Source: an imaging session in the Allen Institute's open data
# When a picture stops changing, a third of the interneurons in visual cortex grow more active

A picture that stays still might be expected to matter less and less to the visual cortex. The inhibitory neurons of this mouse did two other things. About a third of them stayed at a low level for the first ten seconds of a motionless grating and then climbed, partly in step with the animal's restlessness, until a new grating pushed them back down. While they were high, a small movement of the body excited them about twice as strongly as before. A partly overlapping set, lying mostly deeper, kept reporting which grating was on the screen, and did so as accurately after 25 seconds as after three.

The inhibitory population therefore carried both what the picture was and, roughly, how long it had been there. It did so in an animal whose licking showed no sign that it had learned to use the picture at all.

## The circuit and the experiment

Cortical inhibition comes from several families of cells. Parvalbumin (PV) cells inhibit the bodies of excitatory neurons, and somatostatin (SST) cells inhibit their dendrites. Cells that make vasoactive intestinal peptide (VIP) mainly inhibit SST cells and are inhibited by them in return. Layer 1, at the surface, has inhibitory types of its own. In this mouse the calcium indicator jGCaMP8s was targeted to all inhibitory neurons, so every family name attached to a response below is a guess.

The recording followed 511 cell bodies in the primary visual cortex of a four-month-old male for one hour. They lay in eight planes from 40 to 310 µm deep, each imaged about 11 times a second. Activity is given as ΔF/F, the fractional rise in fluorescence above a cell's baseline. Cells count as responsive at p < 0.001, and shading around curves shows standard errors.

The mouse was in the first stage of learning a change-detection task. A stationary grating stayed on the screen and turned by 90° at unpredictable moments, 292 times in all. A lick within one second earned water, and 15 changes came with free water. On 44 sham trials the scheduled moment passed with no change. Shams and premature licks postponed the next change, so gratings lasted from 6 to 53 seconds, with a median of 9. Later stages of this task use brief flashes, which leave no time for the slow behaviour seen here.

The mouse hardly ran, exceeding 5 cm/s for about 1% of the session. It sat on its wheel and fidgeted.

## 1. Climbing cells rise as the grating ages

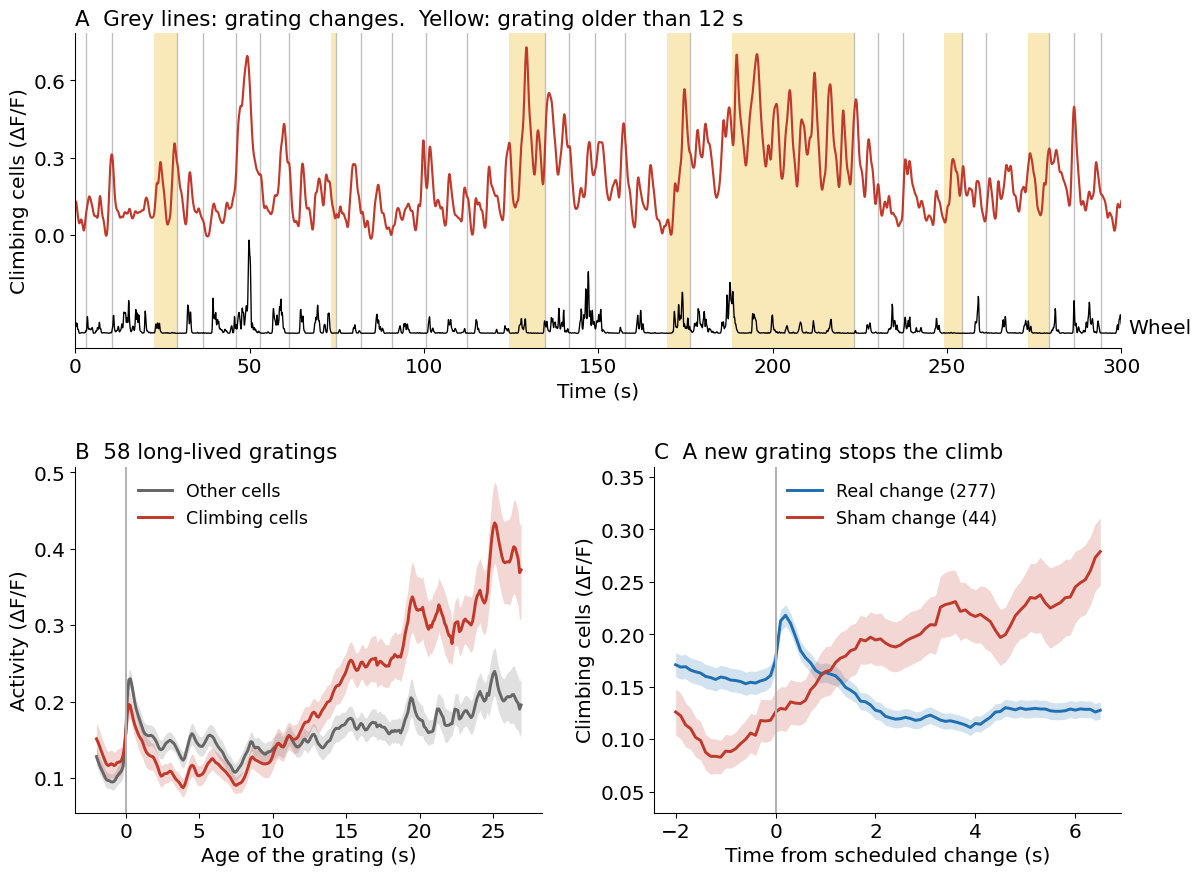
Fifty-eight gratings lasted longer than 17 seconds. During these, 159 cells (31%) were more active after the fifteenth second than between the third and eighth. Only seven cells did the reverse. When the activity was shifted in time relative to the gratings, fewer than ten cells passed as climbers. These climbing cells form the upper end of a continuum, with no sharp border between them and the rest.

Climbing cells identified in one half of the session rose from 0.11 to 0.27 ΔF/F in the other half, and they rose during 53 of the 58 gratings. Their average stayed nearly flat for about ten seconds before turning upward (panel B). The rise appeared with all four gratings and was as large in the second half-hour as in the first. On single occasions it looked like a run of surges on a raised floor (panel A shows a strong example). Climbing cells made up 37 to 40% of the cells between 80 and 198 µm, 20 to 34% deeper down, and 17% at 40 µm.

Gratings grew old largely because the mouse licked too early, so a restless animal is the obvious rival explanation. The sham trials test this, because the computer chose whether the picture changed. Between 3 and 6.5 seconds after a sham, the climbing cells stood at 0.23. After a real change they stood at 0.12, although they had started somewhat higher (panel C). The gap remained after allowing for movement, licking and starting level, and it did not depend on water. The reset was only partial at first: after a grating older than 15 seconds, the cells fell from 0.26 to 0.19 within three seconds.

Movement does account for part of the climb. Gratings during which the mouse grew more restless produced larger climbs, and discounting movement, licking, reward and slow drift left 55% of the effect and about half as many climbers. Yet the cells still climbed during 24 of the 27 long gratings in which movement declined. The signal also belonged to the cell bodies, which brightened more than three times as much as the surrounding mesh of axons and dendrites, the neuropil.

One candidate mechanism is a slow release from inhibition. In other work, high-contrast gratings suppress VIP cells and drive SST cells (eLife 2020, PMC7591255). Over ten seconds of a drifting grating in running mice, most SST cells weaken while VIP and PV cells strengthen (Nature Communications 2022, PMC8873261). In trained mice, VIP cells ramp up between familiar images and are cut off by the next one (eLife 2020, PMC7043888). The climbing cells may be a much slower version of this, with VIP cells prominent among them.

Two observations keep that reading uncertain. The published adaptation has time constants of three to four seconds in the SST population and six to eight in the VIP and PV populations, whereas this climb had barely begun at ten. And very few cells here declined as the climbers rose, so the tiring source of inhibition was not found. The climb also starts at about the age when a grating is usually replaced. It could therefore reflect growing arousal in an animal facing an overdue screen, which cannot be excluded without a record of the pupil.

## 2. Climbing cells respond twice as strongly to movement when the grating is old

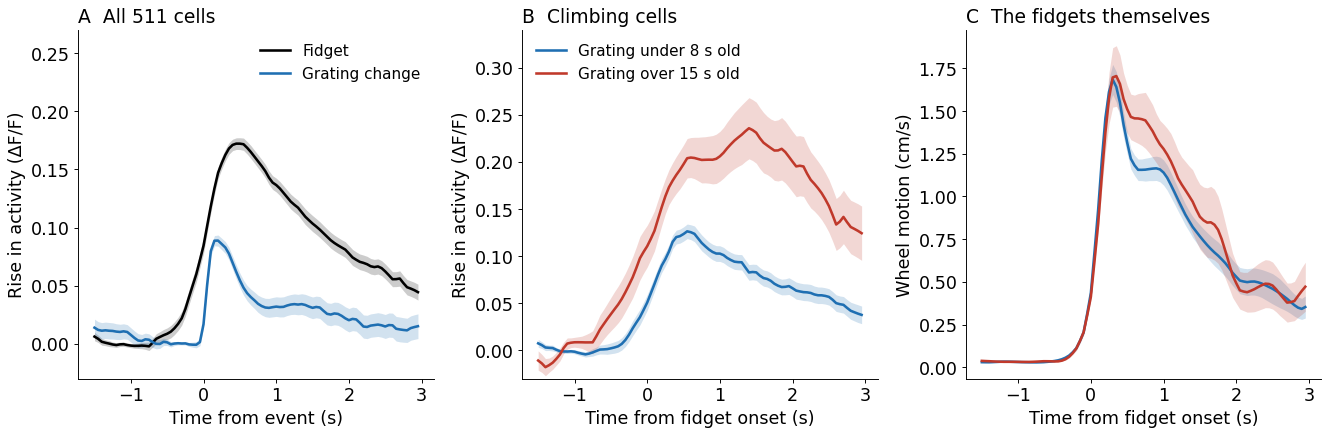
The mouse made 275 isolated fidgets, brief movements out of stillness that rocked the wheel back and forth through a median of 1.4 cm. Most came with a lick. These small acts excited 460 cells (90%) and suppressed 11. The population response peaked at 0.17 ΔF/F, twice its response to a change of grating (panel A). Fidgets without a lick were nearly as effective. Over the hour, movement and licking predicted 14% of the median cell's variance beyond what anything else did, against 4% for the gratings.

The cells began to rise about 0.3 seconds before the wheel did. That lead, and the predominance of rises over falls, argue against the brain simply shifting under the microscope. The neuropil brightened almost as much as the cell bodies, so this is a very widespread signal, and the exact fraction of cells deserves caution.

The climbing cells' response depended on the age of the picture. A fidget raised them by 0.09 when the grating was under eight seconds old and by 0.21 on the 49 occasions when it was over fifteen (panel B). These rises are measured from the level just before each fidget, so they come on top of the climb itself. The wheel movements were of similar size in the two cases (panel C). The remaining cells changed less, from 0.10 to 0.15.

Locomotion is known to excite PV, SST and VIP cells during visual stimulation, while in darkness the SST cells largely stop responding to it (eLife 2016, PMC5030095). There, visual input enabled a response to movement. Here a fresh picture seemed to restrain one. A plausible account is that movement sends much the same input each time, through neuromodulatory or motor-related pathways, and that a fresh grating holds the climbing cells too far below threshold to respond fully. A difference in movements that the wheel cannot sense, such as those of the face and eyes, remains possible.

## 3. Many cells, especially deeper ones, keep reporting the grating

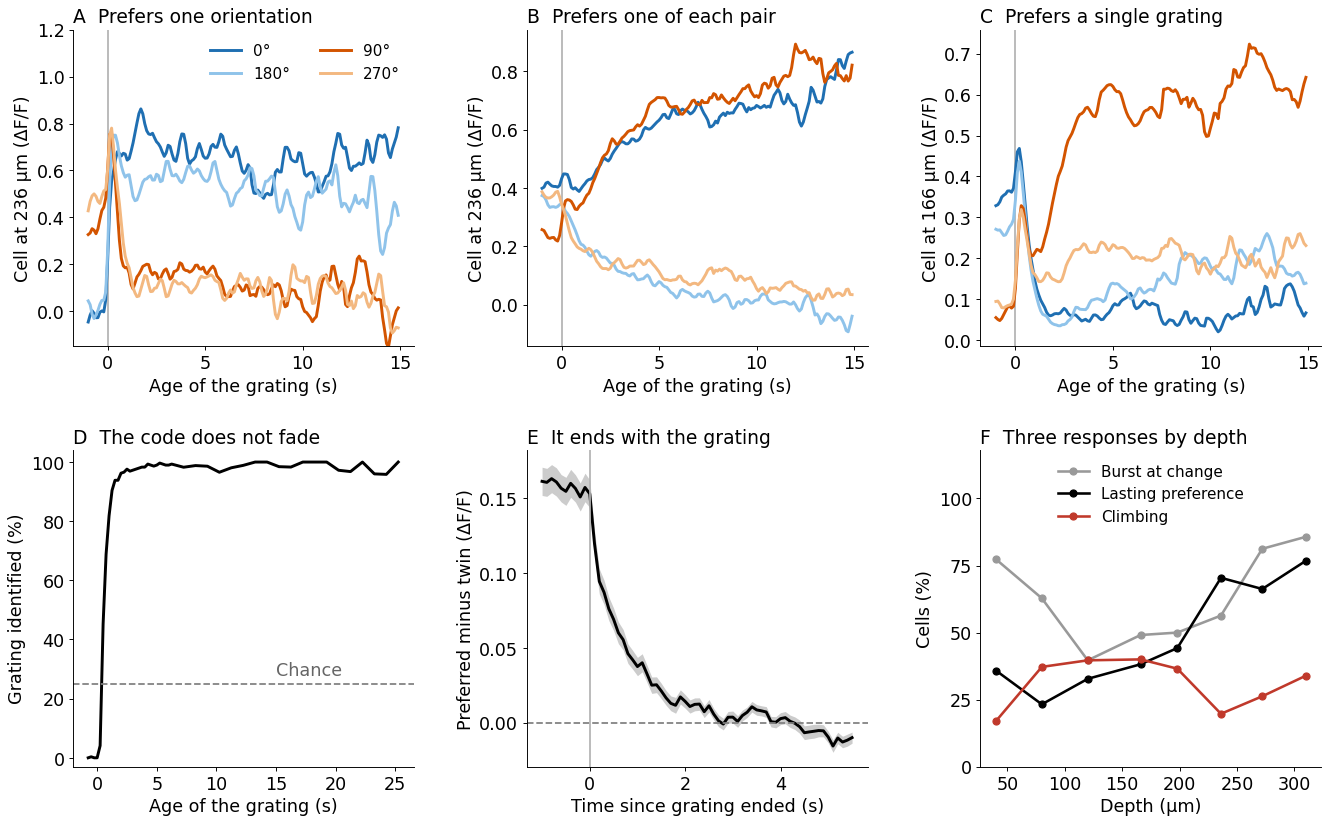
Between 3 and 5.5 seconds after a change, well after the initial burst, 248 cells (49%) still distinguished among the four gratings (examples in panels A to C). They made up 71% of the cells at 236 to 310 µm and 29% of those at 40 to 120 µm (panel F). Movement did not differ among the gratings and did not explain these preferences. Removing the neuropil signal in full, along with slow drift, left much the same picture, at 67% against 28%. The difference with depth was one of degree, since the superficial cells together still identified the grating on 95% of trials.

The pattern did not fade. A readout built from all the cells in these early seconds, and tested on other trials, named the grating correctly in 290 of 291 cases at five seconds, 63 of 64 at fifteen seconds and all 21 at twenty-five seconds (panel D). It worked equally well when the mouse had been still for three seconds, so it did not need body movement to refresh it.

Some preferences took time to form. Among 111 strongly selective cells, the median cell reached half of its final preference in 0.6 seconds, but 35 needed more than a second. The cell in panel C gave a brief burst to every grating, dipped, and only then rose for its favourite.

Preferences also held across the hour. Of 125 cells that were selective in the first half, 74% had the same favourite in the second, where chance would give 28%. A readout built on the first twenty minutes was 97% correct in the last twenty.

The most selective cells were seldom climbers. Among the 48 cells for which grating identity explained over a quarter of the trial-to-trial variance, only seven climbed. The sustained signal may reach the deeper cells from layer 4, which receives the main input from the thalamus and begins near the deepest plane. The slow risers could be SST cells, whose excitatory synapses are known to strengthen during continued firing. Slow calcium handling in those cells would give a similar appearance.

## 4. These cells distinguish gratings of the same orientation

The four gratings were rotated by 0°, 90°, 180° and 270°. They form two pairs of twins, because a stationary grating turned through 180° keeps its orientation and can differ only in where its light and dark bars fall. A cell that cared only about orientation would treat twins alike, as the cell in panel A nearly does.

Most did not. Of the 248 selective cells, 209 distinguished at least one pair of twins. Orientation accounted for only 29% of the differences among their responses, about the one-third expected if the four gratings were simply four unrelated pictures. Some cells, like the one in panel B, responded almost equally to two perpendicular gratings and fell away during both of their twins.

The preferences were lopsided. The 90° grating was the favourite of 108 cells, against 60 for its twin and about 40 for each of the others. The neuropil also favoured 90° at every depth, but the cells kept their bias when it was subtracted. Of 67 cells that distinguished both pairs, 30 favoured the combination of 0° and 90°, and 28 of those lay between 198 and 272 µm. Another 23, scattered through all depths, favoured 180° and 90°.

The simplest guess is that these cells report whether a light or a dark bar covers their part of the visual field. Two perpendicular gratings can put the same brightness on one spot, and all the cells in this 400 µm patch look at roughly the same region. Mouse visual cortex contains domains dominated by responses to light or to dark (Nature Communications 2022, PMC9072422), and interneurons that pool their neighbours could inherit that bias. However, nearby cells were not detectably more alike than distant ones within the patch. Receptive fields were not mapped, so the brightness account is untested. Stray light from the screen is a poor explanation, since the preferences differed among cells and often took seconds to develop.

## 5. The burst at each change does not wear out

Unrewarded changes of grating briefly excited 324 cells (63%) and suppressed seven. The population peaked after about 0.15 seconds and had fallen halfway back by 0.6 seconds. The burst appeared in 77% of cells at 40 µm, 40% at 120 µm and 86% at 310 µm (panel F of the figure above). Much of it was shared with the neuropil, especially near the surface: subtracting that signal in full left 40%, 24% and 70% at the same depths. The burst was thus clearest in the deepest cells, with a weaker second peak in layer 1. Thalamic axons end both in layer 1 and in and just above layer 4, which could produce this profile.

Nearly 300 repetitions did not weaken the burst. With the mouse still, it measured 0.084, 0.079 and 0.092 ΔF/F in successive thirds of the hour. It did depend on the recent past, being about 40% larger after a grating older than 15 seconds than after one younger than nine. This would follow if the inputs tuned to the incoming grating had had longer to recover since their last use. It would also follow from a general rise in excitability, since the increase was not confined to the climbing cells.

## 6. Preferences end with the grating, and removing it lifts the population

When a preferred grating was replaced, its advantage over its twin halved in about 0.4 seconds and was nearly gone after two (panel E of the same figure). There was no appreciable rebound on average. The sustained activity therefore follows the current picture. It probably rests on continuing input from the eye, although a new grating could also overwrite a trace held by the local circuit.

At the end of the task the grating went off for the last 20 seconds of the recording, presumably leaving a blank screen. The climbing cells had averaged 0.17 ΔF/F over the preceding two minutes and 0.33 in the final three seconds, and they now rose to 0.53. The other cells doubled their two-minute average, from 0.17 to 0.34. Both groups exceeded 99% of equally long stretches during the task, although the mouse was moving less than usual. The climbing cells had been similarly high before the first grating appeared, though the mouse was moving more then.

This fits the idea that a grating holds the climbing cells down and that an old grating begins to act like an empty screen. It rests on a single event, however, and a cell's climb predicted its rise at the end only weakly (correlation about 0.3).

## 7. The cells registered changes that the mouse did not use

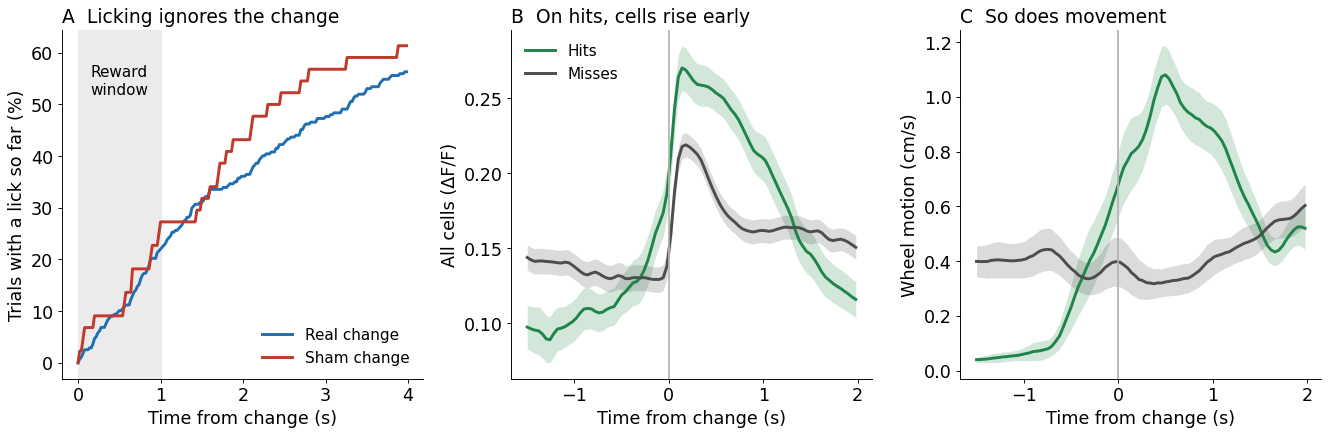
The mouse earned water on 58 of 277 real changes (21%) and made the same response to 11 of 44 shams (25%). Its licks accumulated at about the same rate after both (panel A). The information was present in the cortex. A separate readout, built for the first 0.6 seconds, identified the new grating on 96% of misses and 98% of hits, where knowing only the previous grating would give about 50%. Whatever this mouse had yet to learn, a visual signal in this circuit was not the missing part.

The cells were more active on hits than on misses, 0.26 against 0.21 ΔF/F just after the change, which could be mistaken for attention or perception. But on hits they were already rising before the grating changed, and the wheel was already starting to move (panels B and C). Fifteen of the 58 successful licks came within a quarter of a second. Most hits were probably fidgets that happened to coincide with a change.

Water added little excitation. Activity was lower in rewarded than in dry bouts of licking, but rewarded bouts involved less wheel movement and always followed a fresh grating. Allowing for both, water raised 35 cells and lowered 32, with no net effect on the population or on the climbing cells. In mice learning an auditory task, reward excites most VIP cells across the cortex (eLife 2022, PMC9683790), so this absence counts somewhat against identifying the climbing cells as VIP cells.

## What the session suggests

In this one mouse, inhibitory activity in front of a still picture did not settle to a constant level. A brief burst marked each change, many cells, especially deeper ones, held the identity of the pattern, and after about ten seconds a broad group became more active and more responsive to the animal's own movements.

The effect on excitatory neurons was not recorded. If the climbers are mostly VIP cells, they would loosen inhibition while nothing new is happening and might prepare the cortex for the next event. If they mostly inhibit excitatory cells directly, they would help to mute a stale image. Identifying the cell types, and holding gratings for durations that the mouse cannot influence while measuring its pupil, would help decide between these readings.

